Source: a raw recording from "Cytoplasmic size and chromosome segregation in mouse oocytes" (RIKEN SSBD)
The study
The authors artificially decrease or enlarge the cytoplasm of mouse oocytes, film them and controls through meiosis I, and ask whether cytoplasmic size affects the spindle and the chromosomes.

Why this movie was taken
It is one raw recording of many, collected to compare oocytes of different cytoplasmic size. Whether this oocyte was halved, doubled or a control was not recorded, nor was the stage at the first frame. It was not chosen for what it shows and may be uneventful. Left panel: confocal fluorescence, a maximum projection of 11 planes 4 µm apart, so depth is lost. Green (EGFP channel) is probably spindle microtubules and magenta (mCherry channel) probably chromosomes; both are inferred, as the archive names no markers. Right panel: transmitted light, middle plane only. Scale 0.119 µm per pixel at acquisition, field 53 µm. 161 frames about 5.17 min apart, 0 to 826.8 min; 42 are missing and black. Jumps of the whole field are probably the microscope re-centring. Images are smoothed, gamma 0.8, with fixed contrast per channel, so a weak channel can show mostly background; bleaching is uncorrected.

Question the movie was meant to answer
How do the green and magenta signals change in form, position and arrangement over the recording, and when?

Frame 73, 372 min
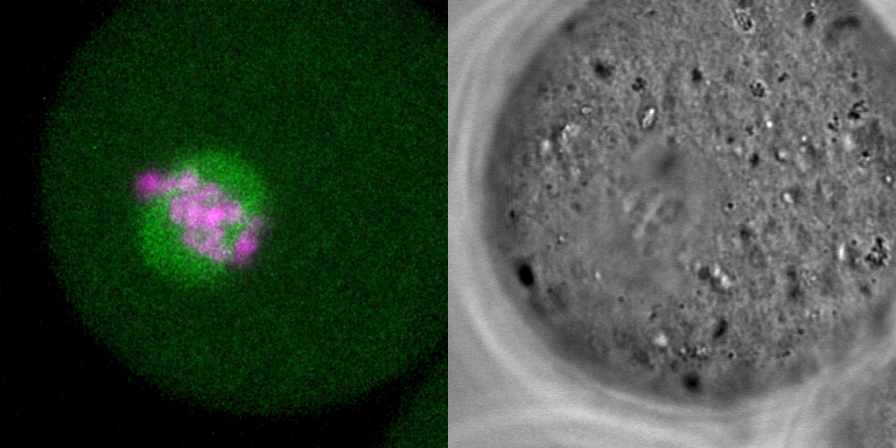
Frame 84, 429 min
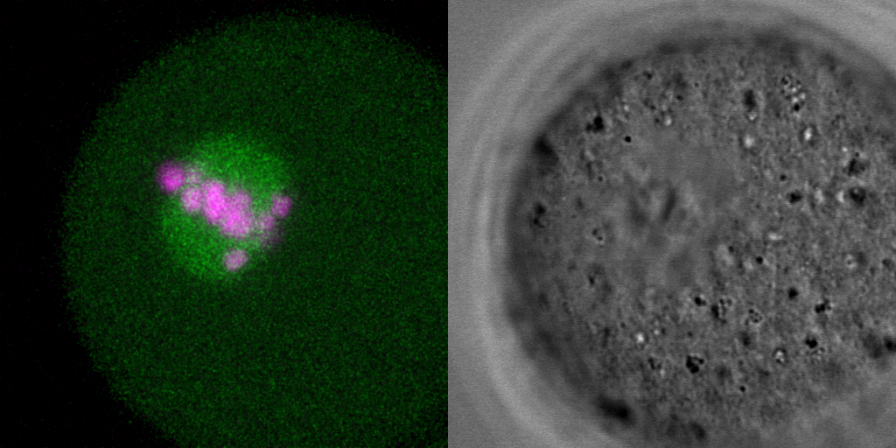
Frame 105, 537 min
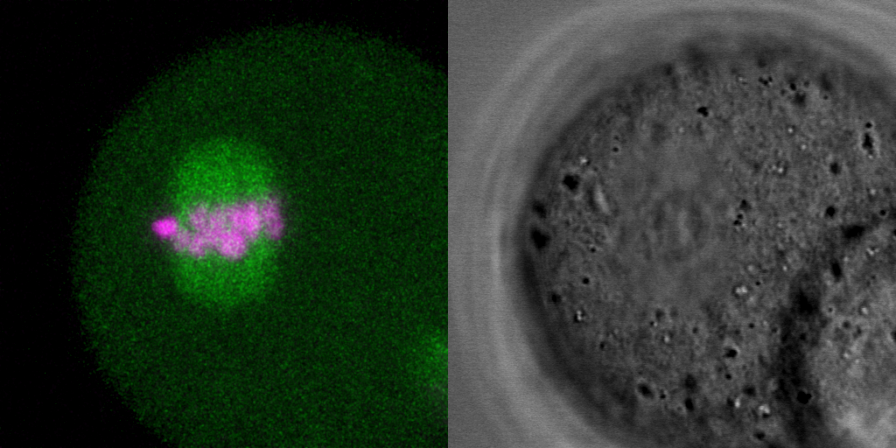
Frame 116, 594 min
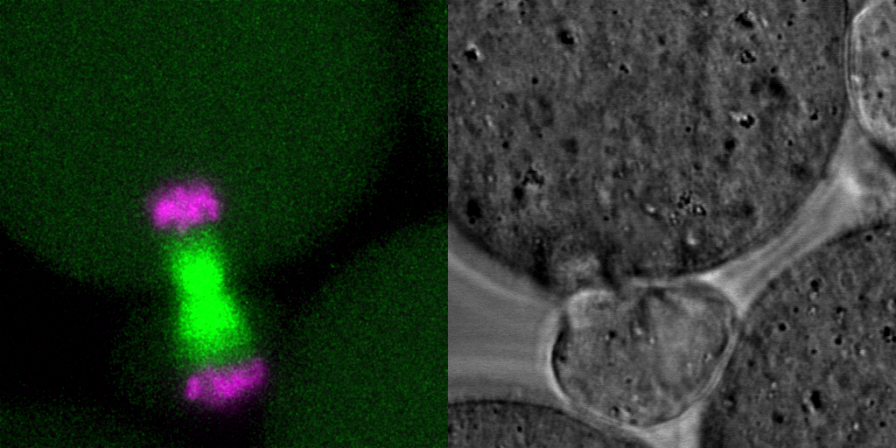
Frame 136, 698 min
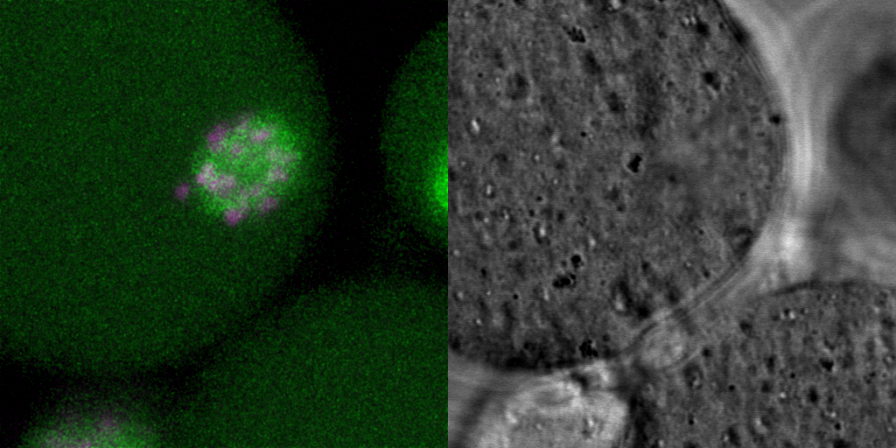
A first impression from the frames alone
The spindle reaches the cortex at or just before anaphase while keeping almost the same in-plane axis. Seen: at 563 min the spindle lies side-on with its lower pole, in projection, at least about 15 µm from the cortex along its axis. By 584-594 min the outer chromosome set is outside the oocyte outline, and the axis points in nearly the same direction. Known: in mouse oocytes, Cdk1 inactivation at anaphase onset can trigger late actin-driven spindle movement. Inference: the preserved axis fits a rapid slide along the spindle's own length and weakens the earlier reading that the spindle simply met the cortex above or below and the cell then rolled. That alternative is still open, because the spindle was displaced in depth and a pole could have been near the curved cortex there. The field also jumped in this interval.

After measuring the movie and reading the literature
Spindle's fast slide is probably a rolling egg
In one mouse egg the division spindle seems to shoot sideways to the cell edge in about 15 minutes, but its polar body was already bulging from the egg's top or bottom, so much of the apparent journey is probably the whole egg rolling over, although the rolling itself could not be measured.

What the claim needs first: a z-stack, or granules tracked through the turn. Neither could be had, so whole-cell rolling is an inference from one event in one oocyte. The first reader's slide lacks the same tests.

In female meiosis I the spindle brings one pole to the egg surface so that a small polar body is pinched off. The reader saw a spindle far from the outline at 563 min and a polar body outside it about 25 min later, and read the steady axis as a fast lengthwise slide.

The large movement is real in projection. The leading pole is 21-22 um from the outline along its axis until 574 min; at 584 min the cell is in anaphase with that end 9.5 um inside; from 589 min it is outside. Frame 113 is missing, so nothing shows arrival before anaphase. The axis holds at 24-32 degrees to 589 min, then turns to 13 and about 0.

The transmitted-light panel changes the reading. At 584 min the polar-body protrusion and side blebs are in focus within the oocyte's disc while its rim is blurred: the spindle is leaving through the surface above or below. The rim then becomes sharp within one or two frames as the protrusion reaches the edge. The simplest account is that the egg rolled until its polar body lay beside it, with the known late migration contributing. A maximum projection can by itself produce the reported gap: it hides a nearby surface above or below the spindle.

The preserved axis does not weigh against rolling, because a roll in the direction the spindle points leaves its projected direction unchanged. The midpoint moves about 30 um in 20 min, on poor late fits; published late migration is 8-9 um. The first step, about 11.5 um along the axis, could be that migration; 3D tracking elsewhere finds an eight-fold acceleration then.

One test came out against my earlier argument. Granules lose coherence here at 574-584 min, but they do so in L8 too, without a change of plane at its rim, so this is not evidence of rolling. An in-plane rotation search had no power, and bleb positions were inconsistent between readings.

Anaphase occurs in 2 of 4 movies. In L8 the spindle lay parallel to the nearby in-plane cortex and protruded there without a long run.

Verdict: a real projected displacement, misread as a slide; most likely (about 75%) an eccentric spindle protruding in depth and a rolling egg. Nearest opened paper: PMC6168559; nothing is established as new. The source paper's full text was not accessible.

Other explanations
1. Rapid slide along the spindle's axis through the cytoplasm (first reader). About 15% as main cause. For: the 574-584 step, about 11.5 um in at most 10 min, lies within about 20 deg of the axis, and published late migration is 8-9 um. Against: about 30 um net (poor late fits); the protrusion is already formed inside the outline at 584 min; a roll along the spindle's azimuth also keeps the projected axis, so the preserved axis does not discriminate.
2. Late migration plus rolling: compatible with the best explanation and likely in some proportion; not separable, because frame 113 is missing and depth is lost.
3. Side-on spindle turning perpendicular to the cortex in anaphase: plausible component; L8 starts nearly parallel. Alone it would hardly carry the midpoint to the outline. About 8% as main cause.
4. Field jump or splice: about 2%. Positions are relative to the oocyte, and protrusion and neighbours are continuous over 114-117.

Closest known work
PMC6168559 (Wei 2018), passages opened, nearest: after MI anaphase onset formin-driven F-actin pushes the spindle about 8-9 um into the cortex, and protrusion never preceded anaphase (20/20). Non-perpendicular spindles are described, midzone 7.1 um from cortex against 23.8. Same: timing, protrusion with anaphase. Different: migration was measured only in spindles staying strictly horizontal, which this movie cannot show. Left as new: nothing established.
PMC7341875 (Wei 2020), passages opened: 3D speed rises 8-fold within about 10 min of anaphase onset; it warns that 2D tracks misstate 3D distance.
PMC8448345, abstract only: parallel-to-perpendicular spindle rotation in meiosis II.
PMC6413239, abstract only: polar body visible only near the focal plane.

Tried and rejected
Granule coherence as evidence of rolling: dropped after the L8 control lost coherence too. In-plane rotation search: no power. Bleb template matching 114 to 115: unstable, ncc 0.35-0.53. Bleb positions by eye: about (2,62) px in one reading, about (-13,25) for the notch and (10,43) for the bright bleb in another, against about (2,58) for the spindle; too inconsistent to claim that they move as one. First patch correlation included the static rim. First circle fit degraded after 115; RANSAC helped little. L8 circle fits from 111 on unusable. Set separation as a tilt measure (15.8, 18.5, 21.5, 23.4 um): L8 elongates similarly, 18.4 to 27.5, so no information.

